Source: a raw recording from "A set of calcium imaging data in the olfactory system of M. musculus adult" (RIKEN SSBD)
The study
The authors use in vivo two-photon GCaMP imaging in adult mice to compare activity during nasal airflow and during odors at several dilutions, at several stages of the olfactory system.

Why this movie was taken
It is one recording of many in that comparison, not chosen for what it shows, and may be uneventful. It is an odor trial, amyl acetate 1:2000 (read from the file label). The site is given as olfactory bulb glomeruli, with signal from mitral/tufted cell dendrites (inferred). The GCaMP variant is not recorded. Artificial sniffing, one cycle per 0.6 s, is also inferred. Both panels show the same 505 x 24 µm strip. Top: fluorescence in gray. Bottom: dF/F against the mean of 36-41 s, with 4 µm blur: black no change, red +30%, yellow +80%, white +150% or more, blue -25%, cyan -50%. There are 253 frames, 0.111 s apart, each the mean of 3 scans, from 36.0 to 63.9 s of a 70 s recording. Stimulus times are not recorded; onset near 43 s is inferred from sampled trials of the series, and the offset is unknown. There is no breathing trace and no motion or bleaching correction.

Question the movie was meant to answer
Does fluorescence in this strip change during the odor trial, and if so where, when and in which direction?

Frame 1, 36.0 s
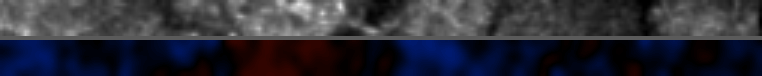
The strip crosses several olfactory bulb glomeruli, balls of neuropil in which axons of sensory neurons sharing one odorant receptor excite the apical tufts of mitral and tufted cells. GCaMP, probably in those tufts, brightens as calcium enters through glutamate receptors and voltage-gated channels, so each patch reports the pooled activity of one receptor channel. Local periglomerular and short-axon cells shape that output by inhibition, so a channel can fall as well as rise. Sensory neurons also respond to airflow itself, in roughly half of glomeruli in earlier rodent work (reviewed in PMC13116878), so artificial sniffing probably drives some glomeruli rhythmically even in clean air. The trial asks which channels amyl acetate adds to, or subtracts from, that background.

At 36.0 s, before the inferred odor onset, the tufts show resting fluorescence: mottled, dendrite-rich patches separated by darker gaps, probably periglomerular cell bodies or vessels, with a thin process crossing the gap beside the brightest patch. The glomeruli are not all at the same level. The brightest sits about 4% above its own 36-41 s mean, while the neighbor across that gap and the glomerulus at the near end of the strip sit 6-7% below theirs; the far-end tissue is close to its mean. That fits ongoing, glomerulus-specific activity, perhaps different phases of the sniff cycle, but one frame cannot exclude slow drift or small tissue movement.

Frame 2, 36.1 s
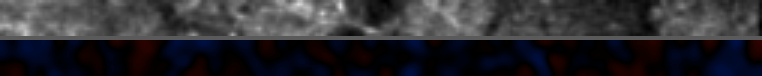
The glomeruli have fallen back close to their pre-odor baseline within one frame. The tufts of the brightest glomerulus lose their modest excess and those of its neighbor across the gap recover from their dip, as does most of the near-end glomerulus, leaving small, weak rises and falls that no longer follow glomerular borders. A reversal in about 0.1 s, a fifth of the inferred sniff cycle, makes slow drift or bleaching an unlikely cause of the earlier difference.

Sniff-locked input could still contribute, with different glomeruli at different phases, but one step cannot show a rhythm. The steps are only 4-6% of resting fluorescence, small enough for calcium unbinding from GCaMP to begin to show within one frame. The tissue moves sideways by only about 0.1 µm, too little to change the mean of a whole glomerulus by even half a percent, so sideways movement does not explain the step; a small change of focus with pulse or breathing still could. Inhibition between the glomeruli is not needed to explain it, and nothing here points to odor.

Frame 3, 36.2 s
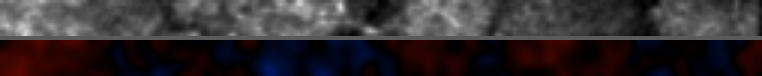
The glomeruli still hover around their pre-odor baseline, but the weak differences are again patch-sized and now partly opposite to those at 36.0 s. The tufts of the brightest glomerulus dip slightly below their mean, while the glomerulus at the near end of the strip rises about 7% and its counterparts across the gap, including the dimmer tissue beyond, rise about 3%. These departures are as small as the earlier ones and come well before the inferred onset, so they are ongoing fluctuation rather than an odor response.

A swap within 0.2 s, a third of the inferred sniff cycle, would suit airflow-driven channels peaking at different phases, but only repetition at 0.6 s would support that. In the near-end glomerulus the dendritic texture keeps its place while brightening, and opposite halves of the patch brighten equally, so neither sideways movement nor detector noise explains it; a small focus shift still could. Nothing here requires inhibition between glomeruli.

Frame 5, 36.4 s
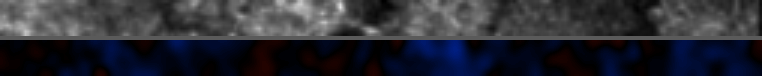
The glomeruli are still fluctuating around their pre-odor baseline, but not all in step. The near-end glomerulus holds its small excess for one more frame and then returns to its mean, while the neighbor across the gap slides over both frames from slightly above its mean to slightly below. The far-end tufts also dip, and the brightest glomerulus recovers to a patchy near-zero level.

The neighbor has now gone from low to high to low in about 0.44 s. That is shorter than the inferred 0.6 s sniff cycle, though these frames may not mark its true troughs, so sniff-locked input is neither confirmed nor excluded. Its oblique bright dendrite fades along with the surrounding tuft, which could mean less calcium but also a slight focus shift. The dip is well under 25% and close to the earlier flicker, so it is not evidence of inhibition.

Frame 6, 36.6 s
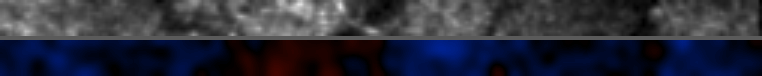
The glomeruli are separating again, in nearly the whole arrangement seen at 36.0 s. The tufts of the brightest glomerulus rise about 3%, modestly and more uniformly, above their pre-odor mean, while the neighbor across the gap sits about 8% and the near-end glomerulus about 6% below theirs; the far-end tissue is also weakly low. The return after about 0.56 s is the first hint of a rhythm near the inferred 0.6 s sniff cycle, as if airflow drove these channels at different phases. One recurrence could still be chance.

The near-end glomerulus and the neighbor across the gap have now risen and fallen nearly together, with the brightest glomerulus moving the other way. The near-end dendritic texture dims in place, which could be calcium falling between inputs or a small focus shift. Sideways tissue movement stays below about 0.2 µm, too little to produce the pattern by itself. All changes remain weak, with no sign of odor or of active inhibition.

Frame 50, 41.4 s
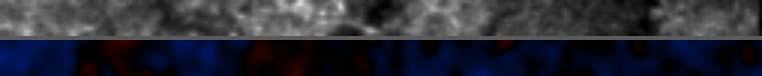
The glomeruli are still in their resting, airflow-driven state after almost five seconds, with no sustained gain or loss in any channel and no sign of odor. The same tuft arrangement persists, and the fluctuations stay weak, within about 12% of the pre-odor mean.

What has strengthened is the case for a rhythm. The near-end glomerulus and the neighbor across the gap have risen together eight times since 36.6 s, at intervals averaging 0.60 s, with swings of about 12-14%; the dimmer tissue beyond and the far-end tufts follow more weakly. The latest cycle is typical: both rose around 41.0-41.1 s and sank by 41.3 s, when the brightest glomerulus was slightly high. By 41.4 s the neighbor is recovering. This suits sniff-locked sensory input reaching the channels, with the brightest glomerulus close to antiphase, though inhibition by local interneurons could also help set the timing.

Sideways tissue movement remains a few tenths of a micrometer and does not share this period, so it cannot produce the alternation; a focus change locked to sniffing is not excluded.

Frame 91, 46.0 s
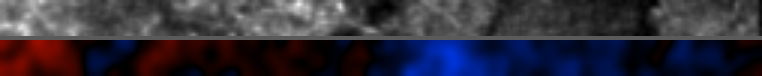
Odor has arrived: the near-end glomerulus fires one large burst while its neighbor across the gap moves into sustained suppression. The near-end tufts leave baseline at 43.3 s and double their fluorescence by 43.6 s, peaking near +113%, then lose half of that in about 0.45 s. Later sniffs do not repeat it: by 45 s the tufts fall back to baseline between small bursts, and the one at 45.9 s reaches only about +15%. One strong volley followed by collapse suits rapid adaptation of sensory input or feedback inhibition within that glomerulus; adapting glutamate input is common in other work (PMC8059884).

Across the gap, the tufts miss their next upswing at about 43.4 s and then stay 12-20% below their mean through every cycle. The dimmer tissue and, from about 44.4 s, the far-end tufts fall by 6-8%. The brightest glomerulus changes little, so uniform bleaching cannot explain the loss.

The timing fits the inferred onset near 43 s. Interneurons may be inhibiting these tufts, or amyl acetate may be reducing their airflow-driven sensory input; tuft calcium cannot separate the two. Sideways movement is too small to matter, but the suppressed tuft's dendritic texture has changed, so a focus shift may contribute.

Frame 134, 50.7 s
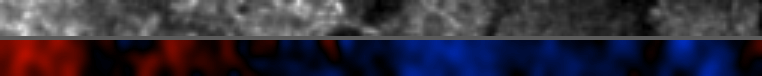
The near-end glomerulus is still being driven in small bursts while suppression persists in its neighbors, so the state left by the large burst at 43.6 s has held almost five seconds. The first response adapted steeply, but what remains does not decline further: near-end peaks run from about +9% to +17%, and at 50.4-50.6 s the tufts swing from just below baseline to about +16%. Each trough clears the gain, which suits phasic, sniff-locked sensory input, slightly stronger than before odor, rather than tonic depolarization.

The glomerulus across the gap stays below its mean throughout, about 17% when the near-end tufts are low and about 9% when they peak. Its ripple is roughly half its pre-odor size, so some rhythmic input probably survives on a lowered level. The dimmer tissue keeps even less of its rhythm. The far-end tufts have been low in every cycle, deepest at about 13% around 49 s, so suppression deepened there, though a local focus drift could contribute. The brightest glomerulus still alternates around its mean, peaking as the near-end one troughs.

Loss of sensory drive and interneuron inhibition both remain possible, and continuing odor delivery cannot be confirmed.

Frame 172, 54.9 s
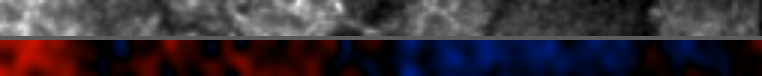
The near-end glomerulus still follows the airflow rhythm while its neighbor across the gap stays suppressed, so the opposing odor-period states have outlasted many cycles. The near-end tufts climb from baseline at 54.6 s to about +20% by 54.8 s, and their peaks since 51 s (16-20%) are, if anything, slightly higher than before. Averaged over these cycles they rise and fall about equally fast, so GCaMP decay does not smear one sniff into the next.

Across the gap the loss is beginning to lift. It still reached 17-18% in the troughs until about 53.9 s, but from then the tufts ease, and at 54.6-54.8 s they move only between 12% and 5% below their mean, highest as the near-end tufts peak. They have not yet reached baseline in any cycle, so rhythmic input probably persists beneath inhibition or reduced sensory drive that is weakening.

The balance has shifted slightly elsewhere. The brightest glomerulus now stays weakly above its mean through this cycle, strongest when the near-end tufts trough, and far-end suppression is somewhat shallower. Relief of inhibition, recovering sensory drive or slow focus drift could explain this; the persistent responses next to it argue against a full return to rest.

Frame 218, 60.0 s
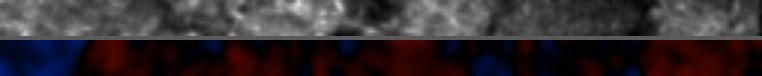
The odor-period state ended within one sniff cycle, at about 55.2 s, and then reversed in both directions, so amyl acetate probably stopped acting then. The near-end glomerulus drops through baseline at 55.1-55.2 s, reaches about 21% below its mean by 55.8 s and regains its level only by about 59 s, its rhythm at first cut to half its pre-odor size. That points to exhausted or inhibited sensory drive: adapted receptors that no longer answer airflow well, or lingering presynaptic inhibition.

The glomerulus across the gap does the opposite. It rises above its mean at 55.4 s, and from 56 s swings between about baseline and +17%, as at 59.6-60.0 s. The dim tissue beyond recovers slightly past baseline, and the far-end tufts climb more slowly, staying 5-16% high throughout the last cycle. Release from interneuron inhibition, or rebound in sensory neurons that odor had inhibited, could explain the overshoot.

The brightest glomerulus and the tissue beside the near-end one also rise, by about 8%. Opposite changes within one cycle argue against bleaching or one-way focus drift, although a reversible focus shift could still contribute. By 60.0 s airflow again drives the near-end and formerly suppressed channels nearly together, as before odor.

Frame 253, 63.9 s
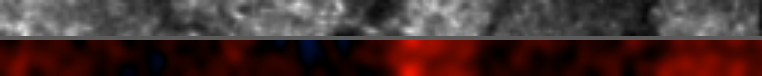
The glomeruli are back in an airflow-driven rhythm, but the formerly suppressed channels ride at a higher level than before odor. The tufts across the gap peak near +16% at 63.2 s, fall to just below their mean at 63.6 s, and peak again at 63.9 s, close to the inferred 0.6 s sniff cycle. The far-end tufts follow more weakly and now trough near baseline, so their raised level at 60.0 s is subsiding. The brightest glomerulus still peaks as they trough and is drifting back toward its mean.

The swing across the gap is only slightly larger than before odor, about 16-17% against 14%, while its troughs have risen from about 8% below the mean to near zero. Much of the overshoot is therefore a raised floor, suggesting added tonic drive or lifted tonic inhibition rather than only stronger sniff-locked input. The near-end tufts have regained a rhythm of pre-odor size, with the odor-period bursts and the undershoot both gone.

Across the gap, the edge facing the process stays raised even at the trough, so residual displacement or focus shift probably adds to the gain there. Whether the overshoot fades is not shown, as the movie ends here.

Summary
Sensory axons sharing one odorant receptor excite mitral and tufted tufts within a glomerulus, and local interneurons inhibit both. GCaMP, probably in the tufts, therefore reports each channel's balance of drive and inhibition. From 36.0 to about 43 s every channel fluctuated weakly with a period of 0.60 s, so artificial sniffing probably drove them. At 43.3 s the near-end glomerulus fired one large burst, peaking near +113% at 43.6 s and mostly gone within a second; afterwards it followed the sniffs with small bursts of +9 to +20% until 55 s. From about 43.2-43.4 s the glomerulus across the gap fell into suppression, 9-20% below its mean until it began easing at about 54 s. The dimmer tissue beyond and the far-end tufts fell less. At about 55.2 s everything reversed within one cycle: the near-end tufts sank to about -21% and needed until about 59 s to recover, while the suppressed channels rose above their pre-odor level and stayed raised to 63.9 s.

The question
Yes: fluorescence changed in both directions, by glomerulus. The near-end tufts doubled at 43.6 s, kept small bursts until 55 s, then fell below baseline until about 59 s. The tufts across the gap lost 9-20% from about 43.4 to 54 s, the far-end tufts up to 13%, and the dimmer tissue up to 10%; afterwards the tufts across the gap averaged about +8%. The brightest glomerulus changed little during odor and rose about 7% after it. The movie clearly answers where, when and in which direction. It ties the changes to amyl acetate only partly, because onset is inferred, offset unrecorded and no blank trial is available. In one companion trial of the same strip, stronger airflow instead raised the glomerulus across the gap (to +58%), the far-end tufts (+46%) and the dimmer tissue (+28%). Their fall here is therefore not simply what a change in airflow does. Abrupt, opposite, reversible changes argue against bleaching. Sideways movement, under about 1.2 µm, changes a glomerular mean by less than about 1%, but focus shift may alter the sizes.

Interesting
1. The suppressed glomerulus kept rippling below baseline at about half its pre-odor swing, and the companion trial shows that airflow excites it. Odor may antagonize airflow-driven sensory input, or interneurons may inhibit the tufts. In other work, falls in tuft calcium nearly always came with falls in glutamate input (PMC8059884), which favors reduced drive. I am confident of the ripple, less of its cause. Imaging glutamate release onto the tufts, alongside calcium, would test it.

2. After odor the near-end glomerulus undershot for about four seconds while the suppressed ones overshot, mainly through a raised floor (troughs from about -8% to near zero) and only slightly larger swings. Sensory adaptation and rebound could do this, or presynaptic inhibition outlasting odor in one channel and lifting in the others. I am moderately confident, because residual focus shift may add to the overshoot. Imaging sensory axon terminals, with and without GABA-B block, over repeated longer trials could separate these.

3. The brightest glomerulus peaked about 0.4 cycle away from its neighbors before, during and after odor, and did the same in the airflow trial. It also rose after the stimulus in both trials, so that late rise is not specific to amyl acetate. Its receptor channel may have a different airflow latency, or lateral inhibition may delay it. I am fairly confident of the phase, less of its cause, at nine frames per second. Faster, motion-corrected imaging at several sniff rates, with interneurons silenced, would test it.

